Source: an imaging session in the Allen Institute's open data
# Some somatostatin cells change their favourite picture when a mouse runs and shifts its gaze

In area AL of one mouse's visual cortex sits an inhibitory neuron that answers just one of eight photographs. It responds to flash after flash of that picture, falls almost silent when the mouse starts to run, and resumes when the mouse stops. It looks like a cell suppressed by locomotion. But this mouse swings its eye sideways at the start of nearly every run and holds it there, and the cell follows the eye.

Many of the other somatostatin (Sst) cells recorded with it show a version of the same thing. Running makes them respond more strongly, as expected. In some it also changes which pictures they prefer, and much of that change tracks where the eye is pointing. Sst cells are often thought of as broad summers of cortical activity. These ones tell pictures apart, in a way that a shift of gaze can rewrite.

## The cells and the experiment

From other work, Sst cells are known to collect excitation from nearby pyramidal neurons and to return inhibition to their dendrites. They also inhibit, and are inhibited by, the interneurons that express vasoactive intestinal peptide (VIP). The two classes have complementary tastes, with Sst cells favouring strong stimuli and VIP cells weak ones (Millman et al., 2020, eLife). Sst activity grows as a stimulus becomes familiar (Hayden et al., 2021, Journal of Neuroscience).

This session followed 18 Sst cells in a seven-month-old male, using the calcium indicator GCaMP6f at about 11 frames per second. Ten lay in primary visual cortex (V1), four at a depth of 150 µm and six at 260 µm. Four more lay in each of two higher visual areas, the lateromedial (LM, 240 µm) and the anterolateral (AL, 265 µm). A nineteenth apparent cell was a faint copy of a deep V1 cell leaking into the shallow plane, and is left out. Activity is given as ΔF/F, the percentage rise in fluorescence above a baseline that includes background light, so dim cells' responses are understated. Stray light from the screen confirmed that stimulus and imaging clocks agreed to within about 40 ms.

For an hour, the head-fixed mouse saw a picture flashed for a quarter of a second every three quarters of a second. The picture repeated and then changed, and a lick after a change earned water. About one flash in twenty was omitted. The eight pictures, lettered A to H here, were familiar from 38 earlier sessions. Five minutes of grey screen and ten showings of a 30-second film came afterwards.

The mouse soon gave up the task. It caught 35 of 64 changes in the first 14 minutes and only 8 of 265 in the remaining 46. Through those 46 minutes it alternated between standing still and running, in bouts of typically nine seconds that filled 36% of the time. The comparisons of running with stillness come from this stretch, when licks and rewards were rare. Sixteen of the cells responded appreciably during the pictures and are called active below.

## Eye position shapes the response to each picture

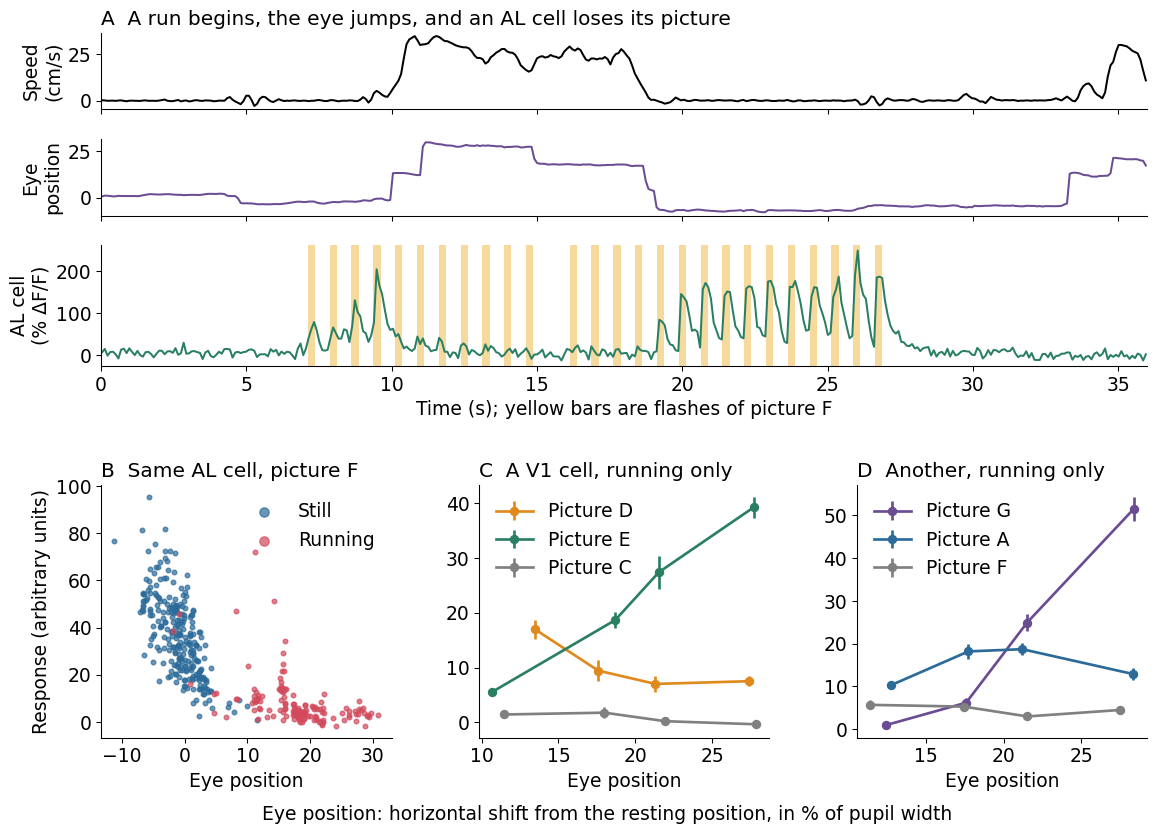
In 71 of 73 runs begun from a standstill, the eye moved horizontally in the same direction. During running it sat a median of 18% of a pupil's width from its resting place. The size of the shift varied between runs, and the eye also wandered a little at rest. This variation allows the effects of gaze and locomotion to be partly separated.

The AL cell that prefers picture F lost about three quarters of its response during running (panel A). Yet much the same loss appeared while the mouse stood still. As the resting eye moved across roughly a tenth of a pupil's width, the response fell from a peak of about 160% ΔF/F to about 50%, and it correlated with eye position at −0.69 (panel B). On six early flashes when the mouse ran slowly without shifting its eye, the cell responded as strongly as at rest. The only active cell that seemed to be suppressed by running was therefore probably just losing sight of its stimulus.

Other cells gained a stimulus. Within running alone, one deep V1 cell's peak during picture G climbed from 8% to 172% ΔF/F as the eye moved further out, while its peak during picture F stayed near 19% (panel D). Another cell's response to picture E grew about sevenfold over the same range while its response to picture D halved (panel C).

During running, eye position improved the prediction of held-out responses in 11 of the 16 active cells, beyond what picture, speed, pupil size and elapsed time could do. In about seven of them the effect differed between pictures. In the two V1 cells shown, the explained share of flash-to-flash variance rose from 12% to 49% and from 33% to 62%. At rest, when the eye moved less, only three cells showed a clear effect.

Neither general arousal nor a shift of the focal plane should raise a cell's response to one picture while lowering it to another. Nor is this a brief reaction to the eye movement itself, of the kind reported in 22% of Sst cells elsewhere (King et al., 2023, eNeuro). The dependence in all three illustrated cells persisted more than two seconds after the eye had last jumped.

The likely mechanism is simple. Each cell draws on a limited patch of the retina, and an eye movement slides a different part of the picture, or perhaps the edge of the screen, into that patch. Receptive fields were not mapped, so this remains an inference. A signal of eye position that acts differently on different visual inputs could look the same.

## Running also amplifies, but mostly when there is something to see

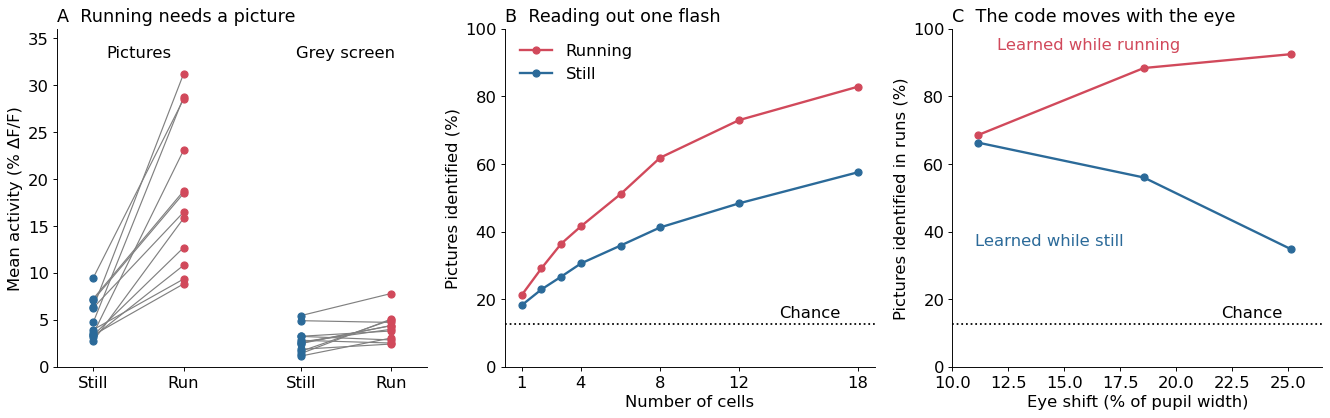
Gaze is not the whole story. The other 15 active cells all responded more during running, by a median factor of 2.5. Between running and still flashes with the same eye position, the factor fell to 1.8, with a 95% interval of 1.4 to 2.2. That estimate rests on only about a hundred matched pairs of flashes, but it suggests a real amplification on top of the gaze effect. Matching pupil size instead left a factor of 2.1, so the arousal visible in the pupil does not account for running either.

Most of the added activity depended on the pictures (panel A). In the twelve cells that pictures excited and running enhanced, running added a median of 11 percentage points of ΔF/F during the last ten minutes of pictures. On the grey screen just afterwards it added 1.6 points, although the mouse ran nearly as fast and shifted its eye the same way. Movement of the brain under the microscope can therefore explain little of the effect.

One AL cell especially marked the start of a run. Across 25 long runs it rose from 4% to 42% ΔF/F in the first three seconds and had sunk to 18% by about ten seconds, while speed and pupil size held steady.

Earlier studies found that running boosts Sst cells during visual stimulation but not in darkness (Pakan et al., 2016, eLife; Dipoppa et al., 2018, Neuron), and the second also saw a rise on a grey screen. The probable explanation here is that running strengthens the visually driven excitation these cells receive, by more than enough to outweigh any added inhibition from VIP cells.

## A handful of cells identify the picture, in a code that moves with the eye

All 16 active cells distinguished among the pictures. The most selective were not in V1: one LM cell and the AL cell that prefers picture F each answered essentially one picture, whereas most V1 cells answered several.

From a single flash during running, a linear readout of the 18 cells named the picture correctly on 83% of held-out trials, against a chance level of 12.5% (panel B above). One cell gave 21% on average, six gave 51% and twelve gave 73%. Dropping the two one-picture cells still left 78%. At rest, when the smaller responses lay closer to the imaging noise, all 18 reached only 58%, which running matched with about eight. The same cells also told running from stillness with 87% accuracy.

Running did more than make the resting code louder. A cell's profile across the eight pictures was highly repeatable within a state, with median correlations of 0.94 during running and 0.90 at rest. Between states the correlation was only 0.60. Eight of the 16 cells changed their best picture, four or five of them clearly and the rest between near ties.

The further the eye moved, the more the code changed. A readout learned at rest identified 66% of pictures in the third of running flashes with the smallest eye shifts, and 35% in the third with the largest (panel C). The information had not gone, since a readout learned during running scored 92% on those same far-shifted flashes. In 15 of 16 cells the profile resembled the resting one less at large shifts than at small ones, and the population trend survived matching for speed.

This is what one would expect if each Sst cell inherits its selectivity from pyramidal cells that look at a particular part of the retinal image, even if it pools them broadly. Thirty-eight sessions of familiarity have left many of these cells without a fixed ranking of the pictures.

## The cells divide up the flash cycle, and two are suppressed by pictures

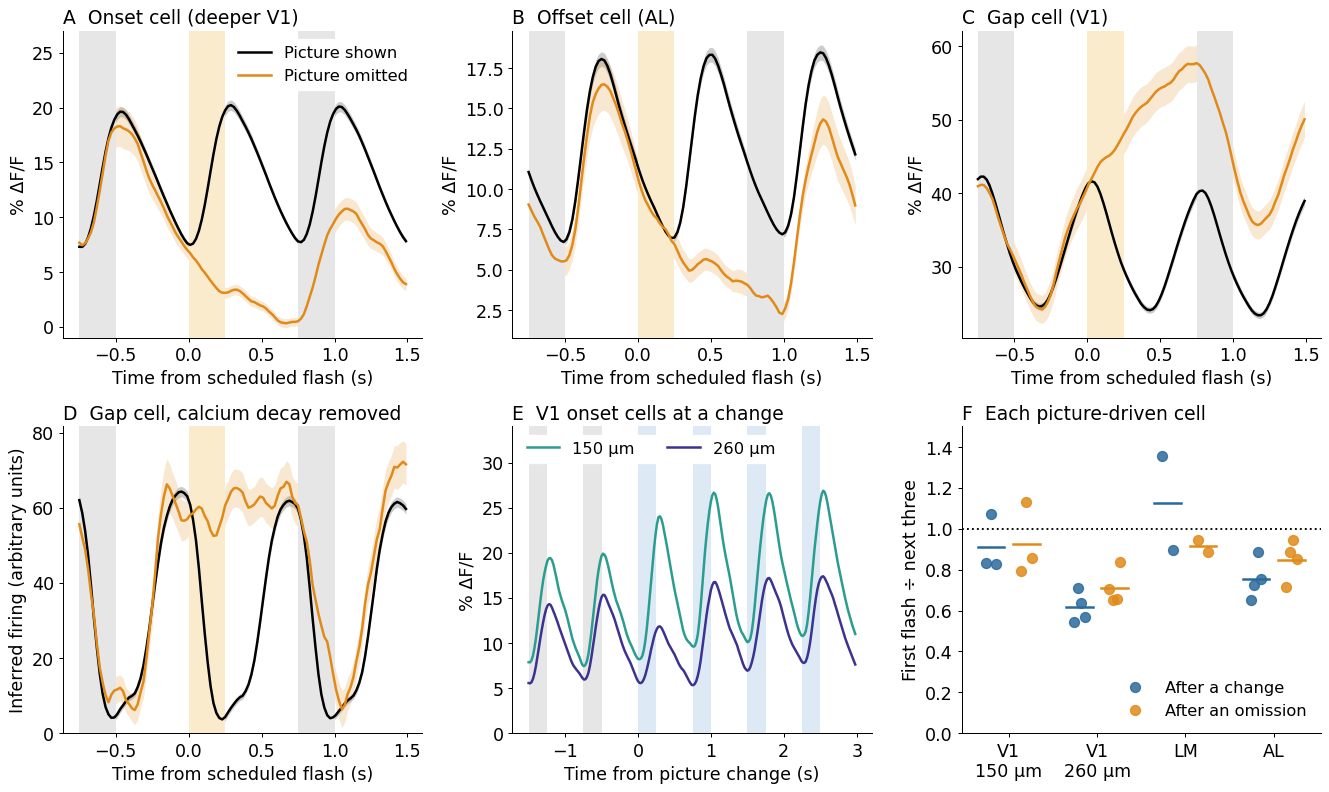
Eleven cells responded to the arrival of a picture (panel A). The seven in V1 were remarkably uniform, reaching half their peak 0.15 to 0.17 seconds after onset. The four in LM and AL got there sooner, at 0.08 to 0.13 seconds, although briefer firing could mimic an earlier start at this frame rate. Two further cells, one each in LM and AL, responded to the picture's disappearance, reaching half their peak about 0.11 seconds after it went off (panel B). When a flash was omitted, both groups simply lacked their usual response. Of the remaining five cells, two in LM were nearly silent and one in V1 was active only sporadically.

The last two, one at each depth in V1, worked in reverse. They were active in the grey gaps, and pictures cut their inferred firing by about 90% on average, or by two thirds if their calcium decays faster than assumed. When a picture was omitted their calcium kept climbing. In the brighter cell it averaged 51% ΔF/F late in the omission, against 29% in an ordinary cycle (panel C). This resembles the ramp that VIP cells show when a familiar picture fails to arrive (Garrett et al., 2020, eLife), and it is unexpected in an Sst cell.

It need not be a signal of surprise. Depending on the calcium decay allowed for, that cell's firing during the omission was 1.0 to 1.15 times its level just before the flash was due (panel D). It seems merely to have carried on, because nothing arrived to stop it. The fainter cell may have risen modestly, to about 1.2 times its earlier level. In both, the activity reached during an omission depended on which picture had come before, ranging from 37% to 75% ΔF/F in the brighter one. That cell was also active on the prolonged grey screen, where running raised it from 11% to 29%, unlike its picture-driven neighbours.

A plausible guess is that these gap cells receive steady excitation, are inhibited by each picture, and rebound afterwards. They may be a distinct Sst subtype. They could also be mislabelled, since this mouse line marks some other interneurons, including about 3% parvalbumin cells in upper V1 (Hu et al., 2013, Frontiers in Neural Circuits). Either way, Sst-labelled cells did not all fall quiet between pictures.

## Deeper V1 cells respond weakly just after a change or a pause

A change of picture is the event this mouse was trained to report, yet 10 of the 13 onset and offset cells responded less to a picture's first flash than to its next three (panels E and F above). Only one, in LM, clearly responded more.

The effect was strongest in deeper V1. The four onset cells at 260 µm gave first responses only 61% as large as the following ones, while the three at 150 µm gave 90%, with no overlap between the groups. The shallow cells also faded over a long series, so that a change raised their response by about 20% relative to the last flash of the old picture. In the deep cells, a change lowered it by about a third. The one-picture AL cell warmed up more slowly still, starting at under 60% of its eventual response and taking about five flashes to level off.

Behaviour explains some of this, because the mouse tended to slow down at a change. On 120 changes with no licking, a steady eye and no switch between running and stillness, the deep cells gave 75% (interval 63 to 88%) and the shallow cells 95% (86 to 105%). The deep cells' deficit was present both while the mouse was working and after it had quit, so it does not require performing the task.

Nor does it require a new picture. When the same picture returned after an omission, the deep cells gave 71% (62 to 82%) and the shallow cells 93% (panel F). At changes, the deep cells gave 55% if the old picture was the weaker stimulus for them and 74% if it was the stronger. Much of the deficit thus seems to reflect how active a cell has just been.

Excitatory synapses onto Sst cells are known to strengthen with repeated use, and either a pause or a new picture could leave them unprimed. Alternatively, both events may briefly recruit inhibition onto the Sst cells. Either would give pyramidal dendrites a moment of reduced inhibition when the sequence breaks. But the indicator itself brightens more per spike when calcium is already raised, which could produce some of this warm-up with no change in firing. With seven cells in two planes, the link to depth is only a lead.

## Shared fluctuations are mostly local to V1

Responses to the same picture rose and fell together across cells. Among onset and offset cells, the correlation averaged 0.30 within a V1 plane, 0.25 between the two V1 depths and 0.15 between areas. With running, pupil and eye position accounted for, these fell to 0.19, 0.13 and 0.04. About 70% of the coupling between areas thus went with the animal's visible behaviour, while more than half of the coupling within V1 remained.

Common input from local pyramidal cells is the probable source of that remainder, although light leaking between the V1 planes may add a little. The evidence for a finer spatial rule is weak. Over lateral distances of about 50 to 350 µm, V1 correlations declined only by an amount compatible with chance. The seven pairs sharing a plane in LM or AL averaged just 0.06.

## Cells nearly silent for an hour wake up for the film

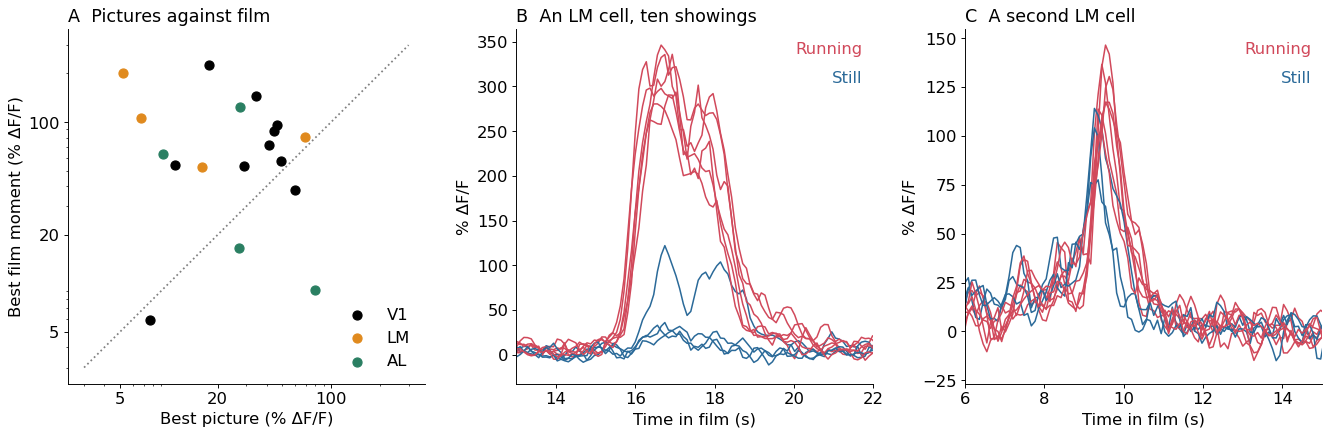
The two LM cells that had barely responded to any picture were neither damaged nor unresponsive. Their best pictures produced peaks of 5% and 7% ΔF/F, close to the noise. Particular moments of the film drove them to averages of 203% and 105%, for only about two seconds in each showing. The second had drifted into view during the hour, but focus is an unlikely explanation, because even during running late in the task their best pictures gave only about 13%.

Sixteen of the 18 cells followed the film reliably, and 14 reached a higher peak than for their best picture (panel A), or 12 if only pictures seen while running are counted. Strength of response to pictures did not predict strength of response to the film. The one-picture AL cell ignored the film altogether, and the brighter gap cell dropped from a mean of 25% ΔF/F on grey to 7%.

Behaviour gated these responses unevenly. One of the two LM cells averaged 304% at its preferred moment on the six showings when the mouse was running, and 50% on the four when it was still (panel B). The other, in the same field of view, responded on every showing, averaging 114% and 83% (panel C). The sporadic V1 cell exceeded 300% on five showings, all during running, and ignored the same moment on the other five. Ten showings cannot separate running from gaze.

The film moves, runs continuously, offers far more scenes than eight pictures do and, judging by stray light, was brighter. Any of these could be what the quiet cells needed, although such brief responses suggest narrow selectivity.

## What this session leaves open

These are 18 cells in one mouse, and the size of the eye shift may be this animal's own habit. Resting brightness drifted over the hour, severalfold in some cells, so slow changes in response cannot be credited to the mouse's loss of interest. During the brief working period no cell convincingly distinguished caught from missed changes.

Within those limits, the activity of these inhibitory cells depends on the picture, on the moment in the flash cycle, on what came just before and on whether the animal is moving. In this mouse, a good part of what looked like an effect of running went with a change in where it was looking.

